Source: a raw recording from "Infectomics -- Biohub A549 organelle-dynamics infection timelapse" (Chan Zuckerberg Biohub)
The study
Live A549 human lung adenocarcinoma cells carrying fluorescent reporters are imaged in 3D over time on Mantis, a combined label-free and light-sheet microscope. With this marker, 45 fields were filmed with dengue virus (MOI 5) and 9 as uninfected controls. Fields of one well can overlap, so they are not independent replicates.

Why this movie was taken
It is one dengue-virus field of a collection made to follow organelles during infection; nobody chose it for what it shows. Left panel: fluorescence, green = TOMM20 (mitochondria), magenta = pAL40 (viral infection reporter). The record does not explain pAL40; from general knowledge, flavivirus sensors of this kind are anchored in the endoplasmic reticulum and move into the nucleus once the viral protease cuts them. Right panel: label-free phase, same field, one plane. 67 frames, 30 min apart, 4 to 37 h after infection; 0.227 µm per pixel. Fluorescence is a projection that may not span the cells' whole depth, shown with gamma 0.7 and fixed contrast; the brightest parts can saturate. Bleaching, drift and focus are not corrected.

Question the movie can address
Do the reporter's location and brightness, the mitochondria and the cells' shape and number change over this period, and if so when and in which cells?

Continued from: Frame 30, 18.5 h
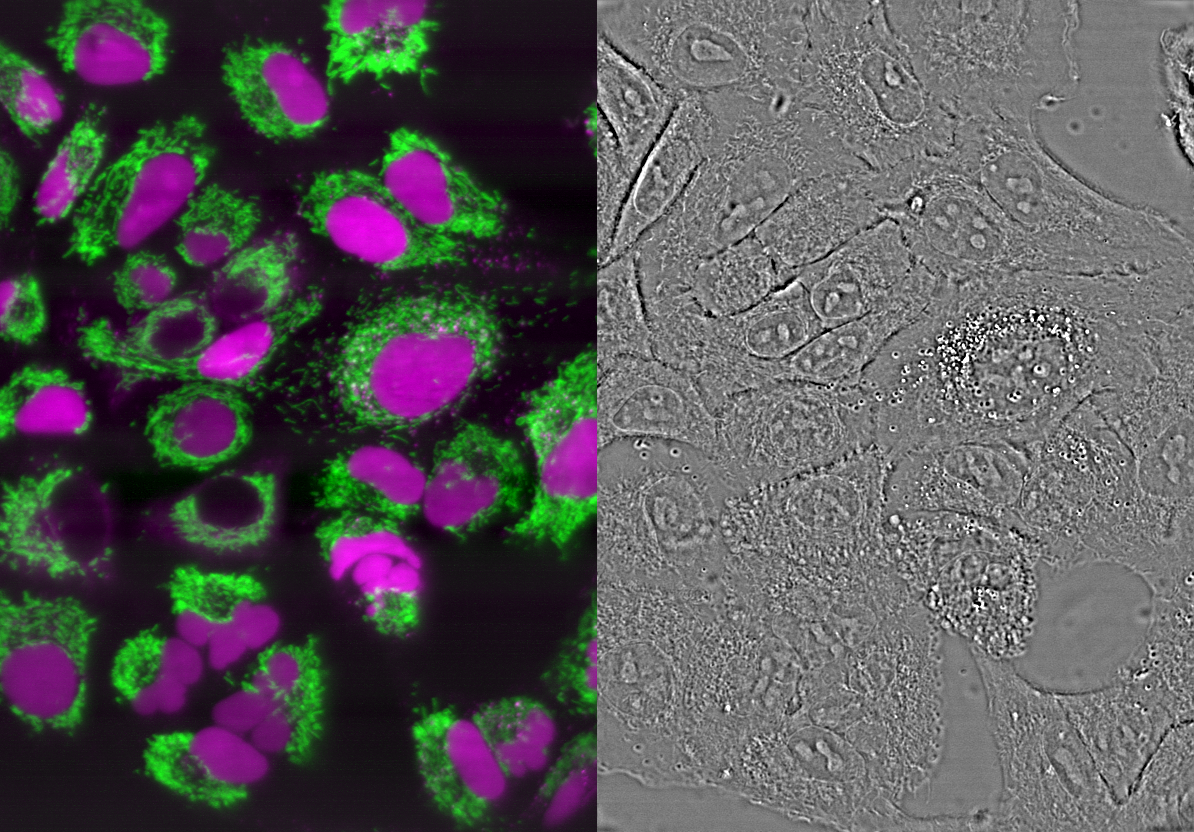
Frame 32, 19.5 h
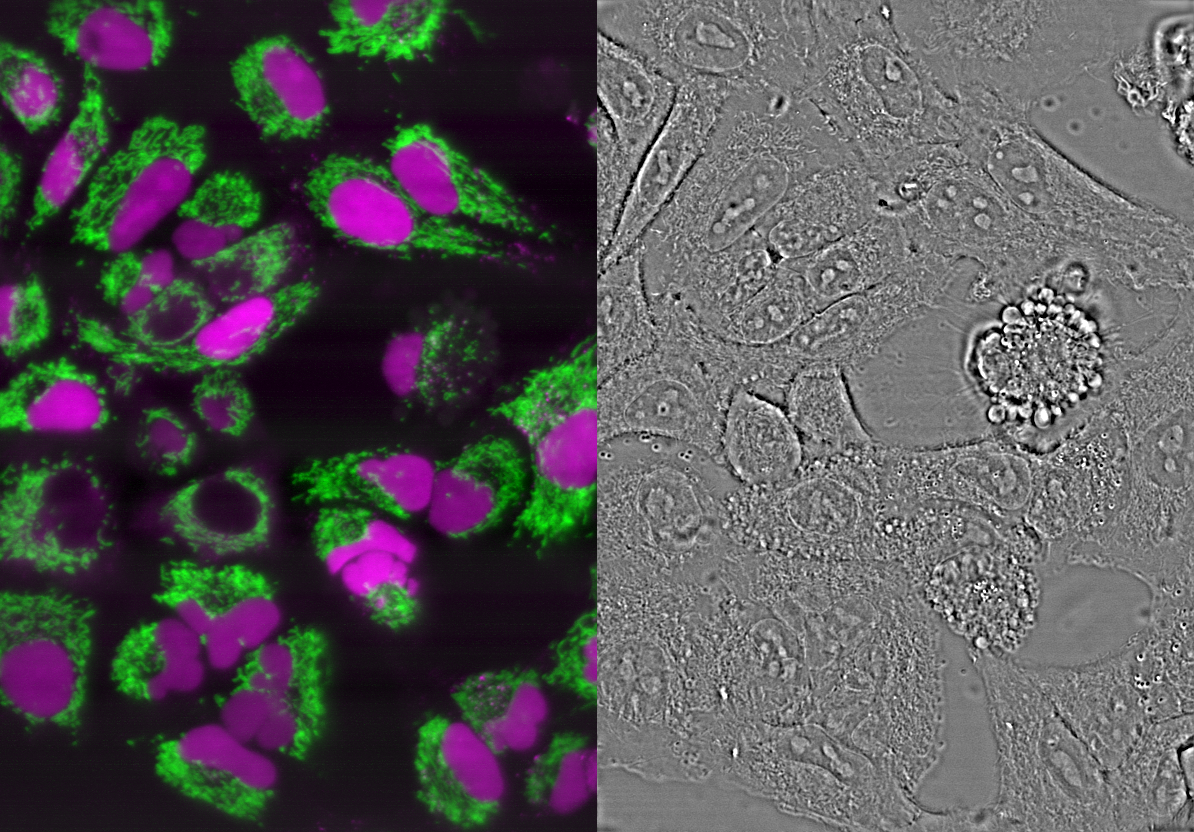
The large cell dies abruptly, most likely by apoptosis. It is still flat at 19.0 h, but by 19.5 h it has torn free of the sheet, leaving bare substrate, and become a sphere crowded with blebs. Its mitochondria are reduced from a perinuclear network to scattered dots, and its nucleus has shrunk to a compact body at one side. Dense blebbing and a retained pAL40-filled nucleus argue against mitosis, where reporter disperses; that retention also makes gross leakage unlikely so far. Because more strongly reporter-positive cells remain flat with threadlike mitochondria, nuclear pAL40 level alone does not predict death. Virus is a plausible cause, but this cell was already granular at 4 h.

Meanwhile the ring-shaped cell below the small-cell cluster rounds at 19.0 h, losing its nuclear pAL40, and is two cells by 19.5 h with weak signal back in both nuclei. The cluster's new daughters respread. The granular cell below the large one contracts further, and the right-edge cell is now shrivelled and rough, supporting its death.

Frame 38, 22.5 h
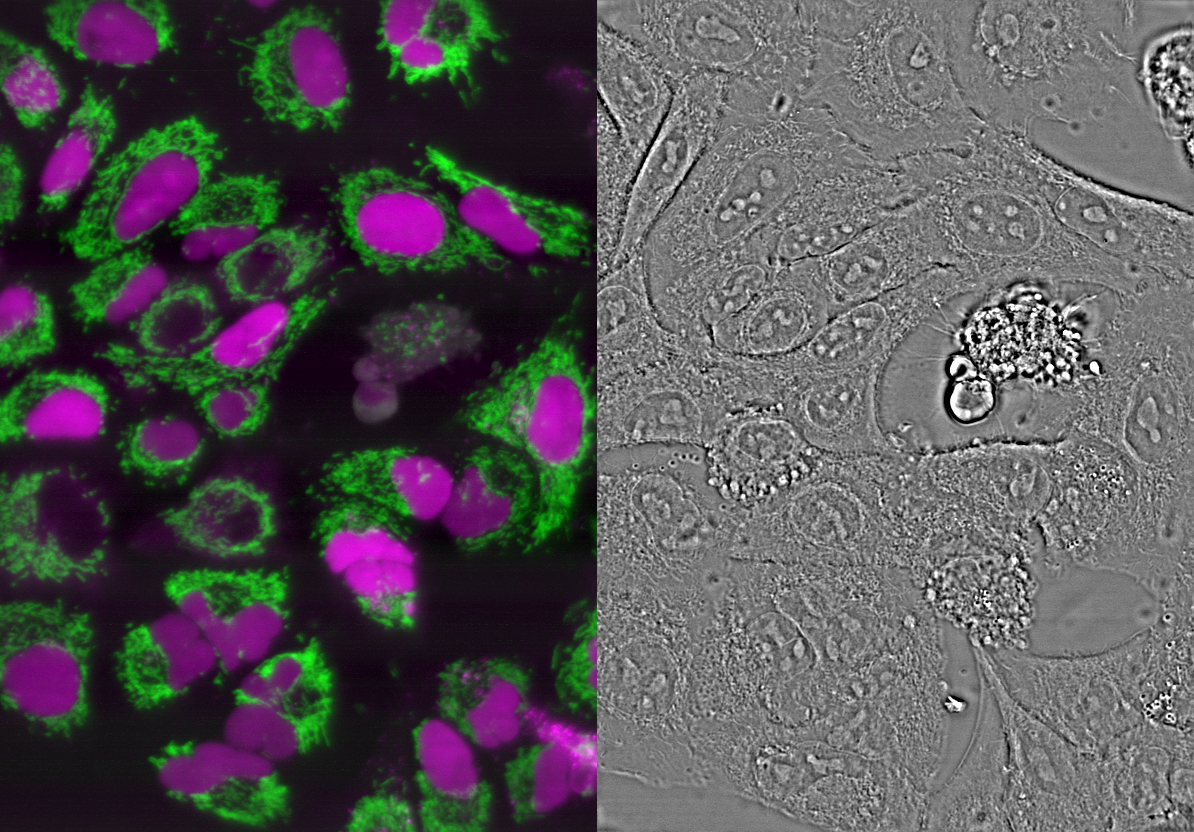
The large cell completes its death, which supports apoptosis. Its compact nucleus rounds up by 20.0 h and is two beads at the cell's edge by 20.5 h, probably packaged chromatin. Their pAL40 then fades over about 2 h while TOMM20 persists only as dim dots, probably through protein loss as membranes fail, though some signal may leave the imaged depth. By 22.5 h both beads give a weak signal in both channels, possibly autofluorescence or mixed contents. The fading overturns the earlier sign that reporter was retained.

Surviving neighbours spread into the vacated substrate, narrowing the gap around the remains.

The daughters below the small-cell cluster rebuild perinuclear mitochondrial rings and regain modest nuclear pAL40, so their division succeeded. One has kept a beaded, granular margin since 20.0 h, perhaps slow respreading or early stress. The granular cell below the dead one stays attached, its bright nuclear lobes more compact.

The cluster's two dim nuclei still lag, and surviving mitochondria remain threadlike despite strong nuclear pAL40.

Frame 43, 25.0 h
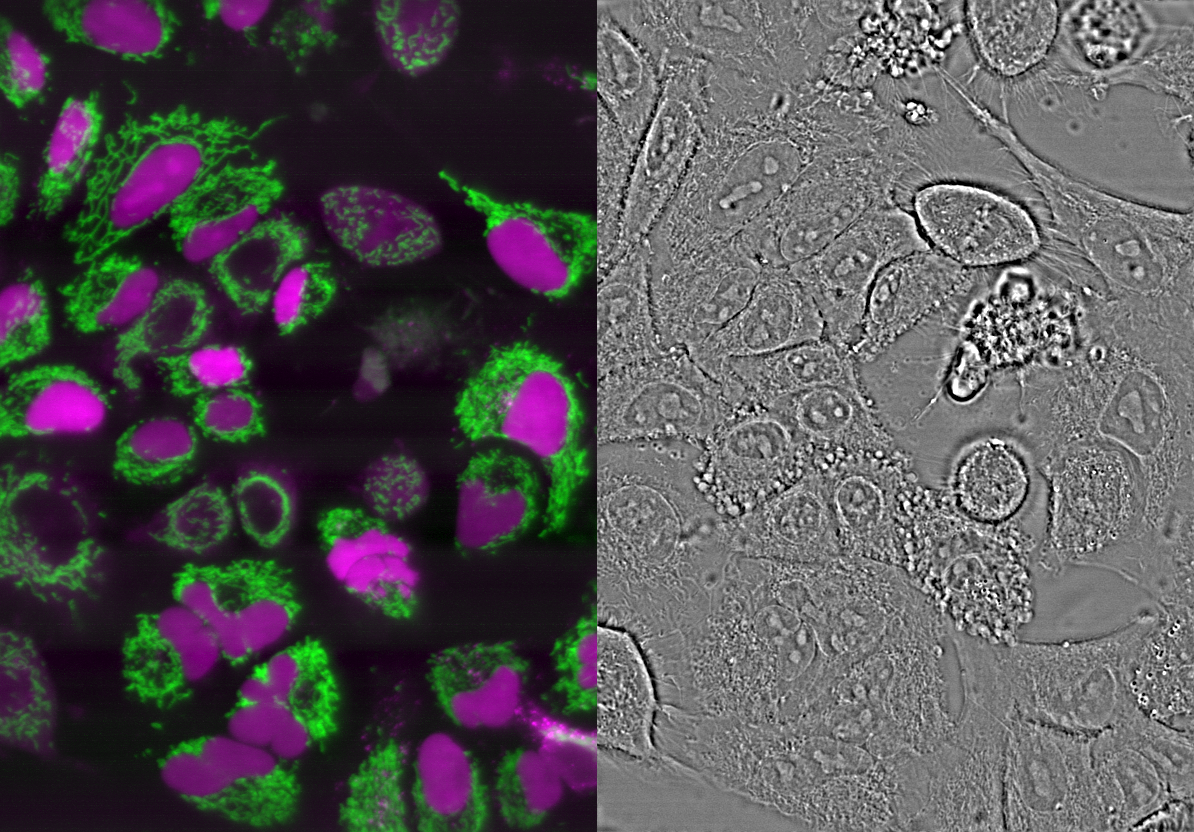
Reporter-rich cells are still cycling in numbers. The cell with the bright elongated nucleus beside the small-cell cluster spills pAL40 through its cytoplasm at 23.5 h, is two small, rough-edged cells at 24.0 h and has two intensely bright nuclei by 24.5 h. A dim ring-shaped cell at the lower left divides in parallel, yet its daughters' nuclei remain dim. Since both pairs have just rebuilt their envelopes, division alone does not set the nuclear level; the amount of soluble reporter inherited probably does, through earlier cleavage or expression.

The cell just below the dead one, whose nucleus was indented at 12.5 h, rounds into a smooth sphere by 24.5 h, while the granular pair beneath it stays attached with both nuclei bright. By 25.0 h the oval-nucleus cell above the remains, one at the top edge and one at the left edge have also rounded. All four show dispersed pAL40 and short mitochondria, which suggests mitosis rather than mitochondrial damage.

Another upper cell dies abruptly, probably by apoptosis: flat at 24.5 h, it is blebbed at 25.0 h, with nuclear pAL40 gone and TOMM20 faint, though part may have left the imaged depth.

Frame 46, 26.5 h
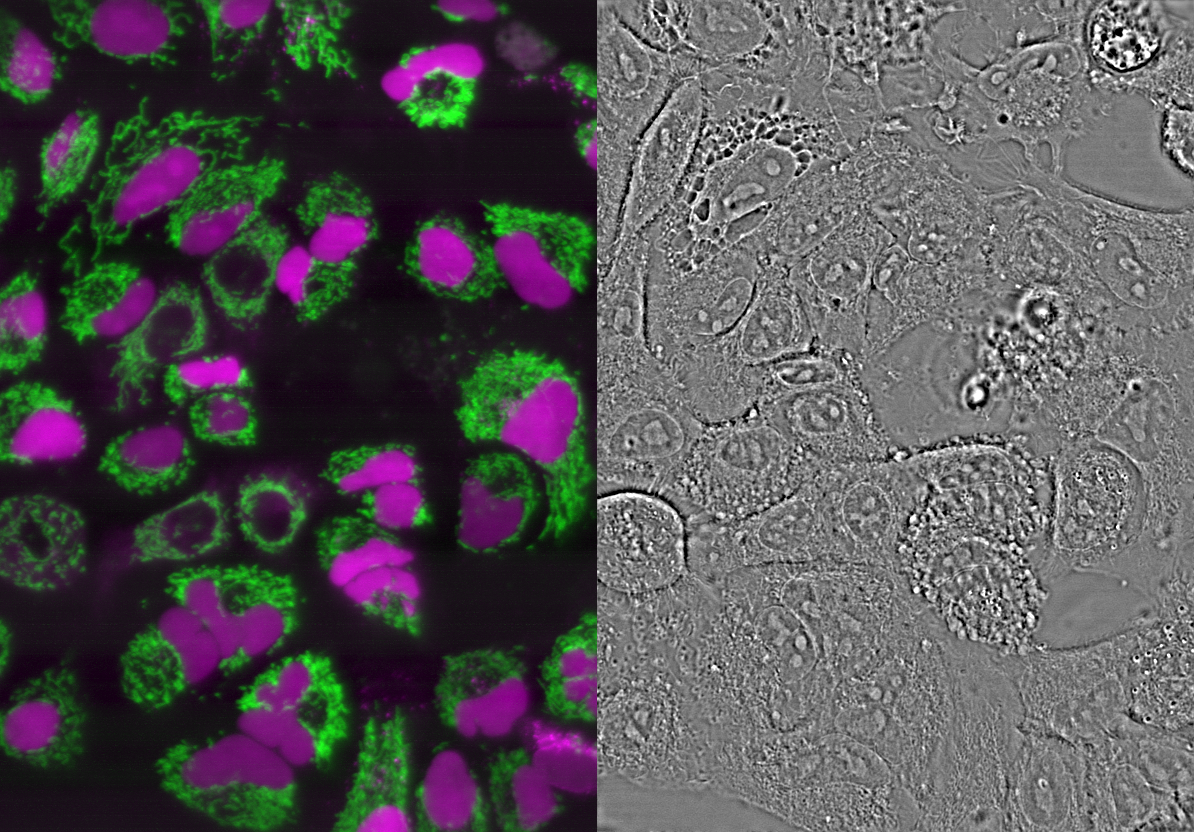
Mitosis finishes quickly in the cells that had rounded. By 25.5 h the oval-nucleus cell above the remains and the smooth sphere below them are each two cells, and the left-edge cell flattens with any sister out of view. The top-edge cell flattens too, but by 26.0 h its very bright nucleus broadens into an arch beside a dense ring of mitochondria, so incomplete cytokinesis is possible as well as a sister beyond the field. pAL40 is back in the nuclei by 25.5 h and keeps brightening, supporting continued import. A large dim cell at the left edge rounds by 26.5 h, probably entering mitosis.

The large flat cell at the upper left shows a new response: vacuoles appear by 25.5 h and crowd its cytoplasm from 26.0 h, while its nucleus stays pAL40-filled and its mitochondria threadlike. Swollen ER or endosomes could explain them; ER-derived vacuoles are known in some flavivirus infections, but the cause is unproven here.

The old corpse's largest bead swells until 26.0 h, then collapses and loses its signal, probably by rupture. The blebbed mass at the top edge gives way to flat cytoplasm with filamentous mitochondria and pAL40 puncta. A spreading neighbour could account for this, but recovery is possible, so my earlier death call is less certain.

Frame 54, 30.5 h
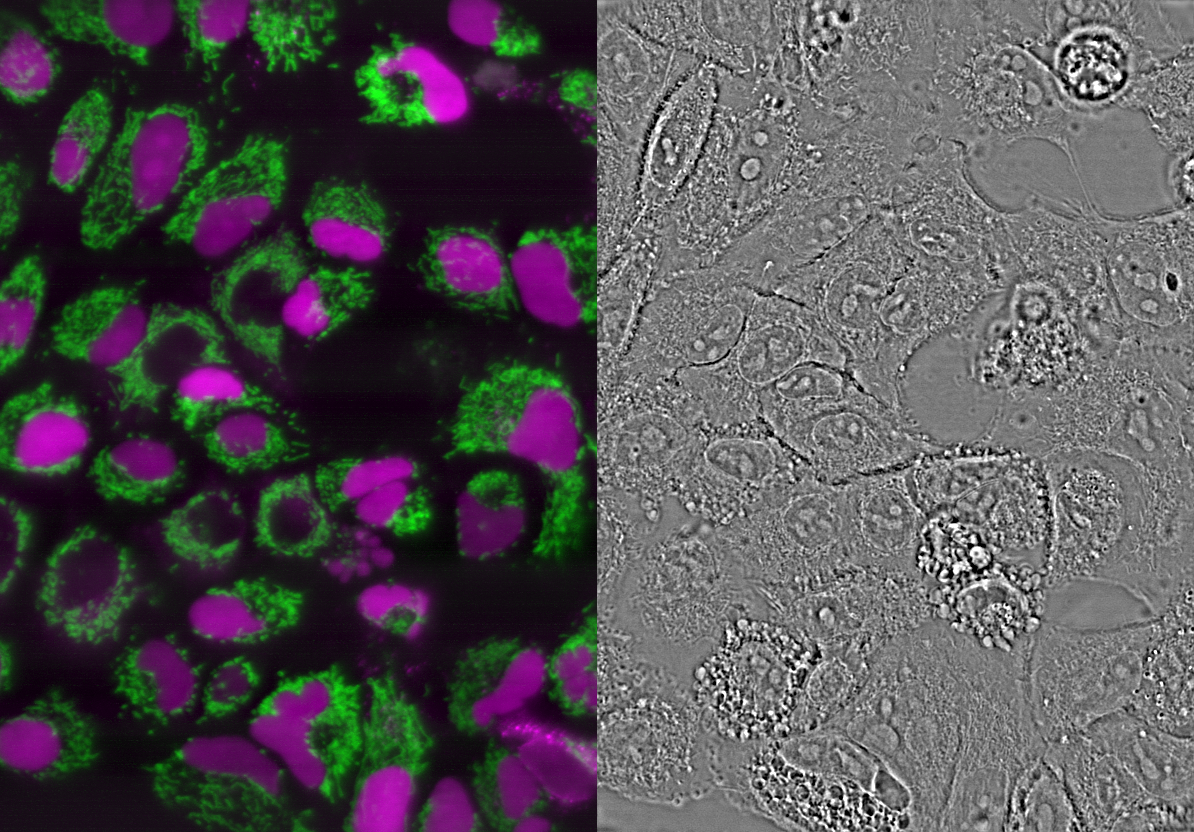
The upper cell of the granular pair below the old remains dies, probably by apoptosis. It is intact at 29.0 h, starts blebbing by 29.5 h, and by 30.0 h is a refractile mass with its pAL40 in dim beads and TOMM20 nearly gone. Its partner keeps a compact pAL40-positive nucleus.

Division continues. The left-edge cell has divided by 27.0 h, and its in-view daughter's nucleus stays dim. A cell in the lower lobed-nucleus group rounds at 29.0 h with dispersed pAL40, is furrowed at 29.5 h and is two cells by 30.0 h; the upper daughter's nucleus is much brighter, perhaps from unequal recovery or depth. The group's lobed outline was therefore partly overlap. Its left neighbour draws back from 29.0 h into a thick rim of blebs but keeps its nuclear pAL40 and mitochondria, so retraction or stress is likelier than death so far.

Vacuolation proves reversible rather than a committed step to death. The upper-left cell's vacuoles are nearly gone by 30.0 h. The cell with a mitochondrial cap beside the granular pair swells along its margin at 28.0 to 28.5 h and clears by 29.0 h, and a lower cell fills from about 29.0 h, its mitochondria still filamentous. The small-cell cluster's two dim nuclei still lag.

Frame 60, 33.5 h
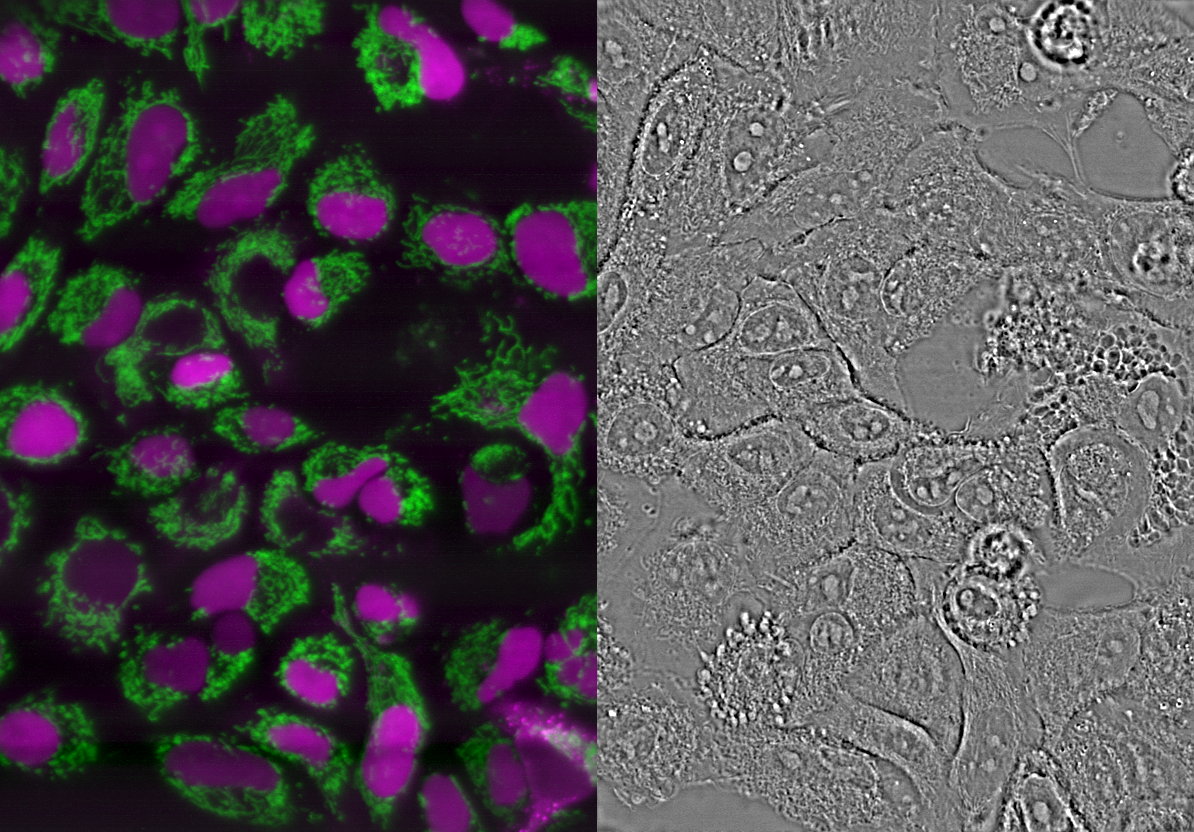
Nuclear pAL40, an irregular nucleus and vacuolation all remain compatible with continued function. The reporter-rich, lobed-nucleus cell in the lower sheet stays flat through 32.0 h. It is round at 32.5 h with pAL40 dispersed and mitochondria in short pieces, pinches at 33.0 h and is two cells by 33.5 h. Both daughter nuclei have already refilled, the upper more strongly, so the lobing did not prevent mitosis.

The lower cell's vacuoles clear by about 32.0 h, a second reversible episode. A large cell right of the old remains becomes packed with them by 33.5 h, its mitochondria still long, curved filaments threading between. Transient osmotic or endomembrane swelling is likely; a viral cause remains unproven.

The recently dead cell shrinks to a compact refractile body as its pAL40 beads disappear, while its granular partner stays attached. Beside them, an elongated cell extends a mitochondria-filled process, which later shortens. The cluster's two dim nuclei still lag.

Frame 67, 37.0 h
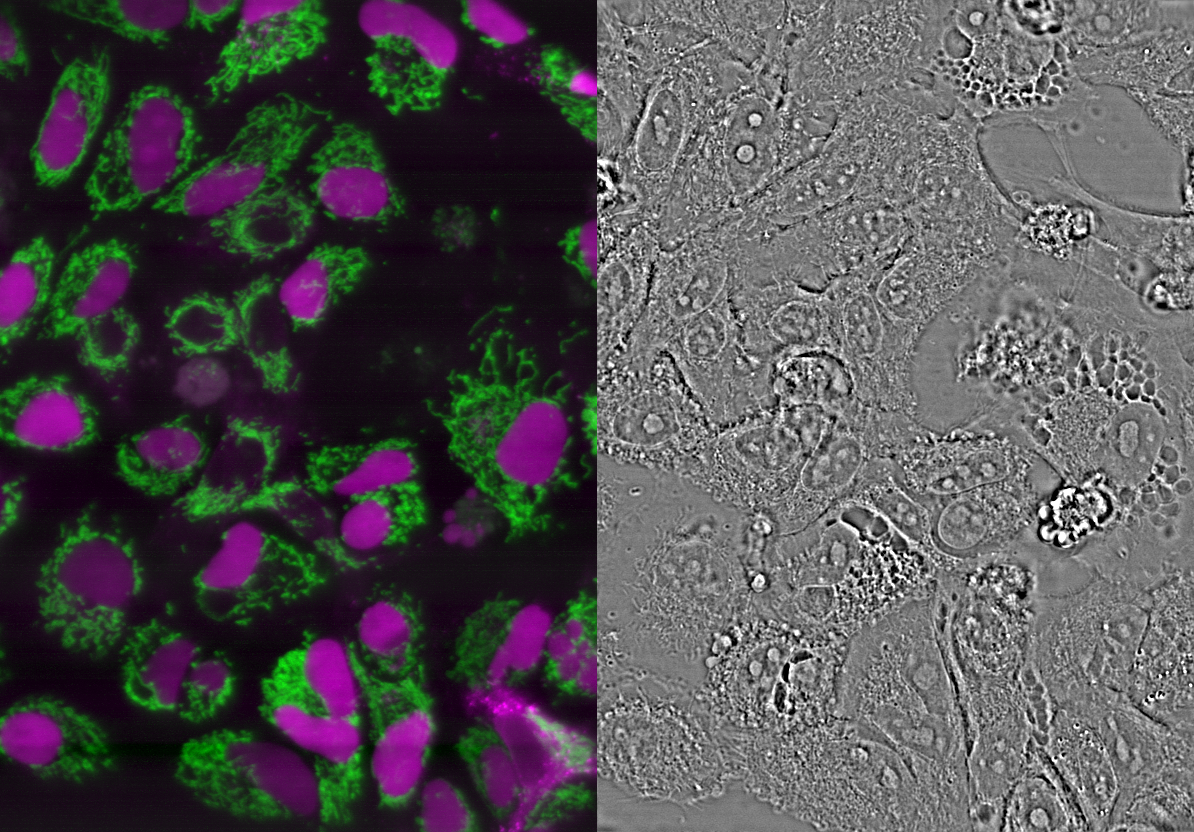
Death now accelerates: at least four cells die, probably by apoptosis, within about 2 h. A cell above the old remains and a small one below the small-cell cluster bleb by 34.0 h. By 35.5 h one of the brightest pAL40 nuclei, beside the cluster, and the weaker nucleus of the cell with a mitochondrial cap also shrink or break up into fading beads, with TOMM20 nearly gone. The capped cell had vacuolated briefly at 28 h. These nuclei differ several-fold in pAL40, so brightness does not predict which cell fails. All four nuclei were nevertheless about four to ten times brighter than their own cytoplasm, whereas the cells followed that keep pAL40 cytoplasmic survive. Virus is a likely cause, but with so few deaths crowding or culture stress remains possible.

The cluster's two lagging cells both divide: one has separated by 35.5 h, and the other is a smooth sphere at 36.0 h and two cells by 36.5 h. They are sisters born at 5.5 h, so their cycle took about 30 h. All the daughters' nuclei stay dim, as expected if little cleaved reporter was inherited.

The large cell's vacuoles recede toward its margins as a top-edge cell fills with them from about 35.0 h and a lower cell from 36.0 h. Survivors' mitochondria remain filamentous to the end, arguing against early, sheet-wide fragmentation.

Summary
A549 cells spread, divide and die around a reporter that, if pAL40 works like published flavivirus sensors, enters the nucleus after the dengue protease cuts it from the ER. At 4 h pAL40 lies mainly in the cytoplasm. It gathers in nuclei from about 10 h, is strong in many cells by 12.5 to 18.5 h, and remains low in some to 37 h. At mitosis it disperses, then refills daughter nuclei within about 30 to 60 min, probably by import once the envelope reforms. More than fifteen divisions occur, many in reporter-positive cells, so protease activity, if that is the signal, does not stop the cycle. TOMM20 shows mitochondria shortening and scattering during mitosis, then regathering beside the nucleus as threads. Deaths, probably apoptotic, begin between 17 and 19.5 h with a cell at the right edge and the large granular cell. One upper cell may die at 25 h, another dies from 29.5 h and at least four at 34 to 35.5 h, with nuclear pAL40 fading and TOMM20 nearly lost.

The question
The movie answers much of it. pAL40 moves into nuclei and brightens, unevenly between neighbours (4.0 against 12.5 and 18.5 h), including in cells that had not divided. Typical nuclei go from about half their cytoplasmic level to several times it. Three uninfected fields stay near half to 0.7 throughout, while two other infected wells repeat the shift, so infection rather than time or leakage is the likely cause. A comparable sensor entered nuclei from about 8 h, with no rise in mock-infected cells [PMC9640912]. Mitochondria change mainly with division or death; survivors remain filamentous at 37.0 h, and the slow TOMM20 dimming also occurs in uninfected fields, so it is probably bleaching. Cells round at mitosis, vacuolate transiently from 25.5 h, and die more often after 34 h. Division adds cells and fills gaps, but migration across the field's edges prevents a true count. Whether infection causes the deaths and vacuoles is not settled: blebbed bodies also occur occasionally in uninfected fields, and no viral marker besides pAL40 is shown.

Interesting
1. Nuclear pAL40 seems to persist through cell lineages. At 24.5 h a bright cell's daughters were bright while a dim cell's daughters stayed dim. Two sisters born at 5.5 h kept a largely cytoplasmic, control-like reporter and divided about 30 h later into dim daughters. Inherited cleaved reporter or uninfected lineages could explain this; expression level alone would not hold the reporter out of the nucleus. Confidence is moderate; lineage tracking followed by staining for viral RNA or NS3 would test it.

2. Vacuoles fill single cells for an hour to several hours and then clear, first in the upper-left cell (25.5 to 30 h), while mitochondria stay filamentous. Similar cells appear in another infected well and were not obvious in the uninfected frames examined. One vacuolated cell died about 7 h after clearing. Reversible ER or endosomal swelling is plausible, a viral cause unproven; ER and endosome markers in infected and control cells would separate these.

3. Death does not follow how bright the nuclear pAL40 is, since strong and weak nuclei fail at 34 to 35.5 h. Yet the dying nuclei that could be measured were all clearly brighter than their cytoplasm, and none of the few cells followed with control-like reporter died. Infection may be necessary without being sufficient. Confidence is low with so few deaths; caspase and viral RNA reporters, with survival analysis across independent wells and controls, would test it.

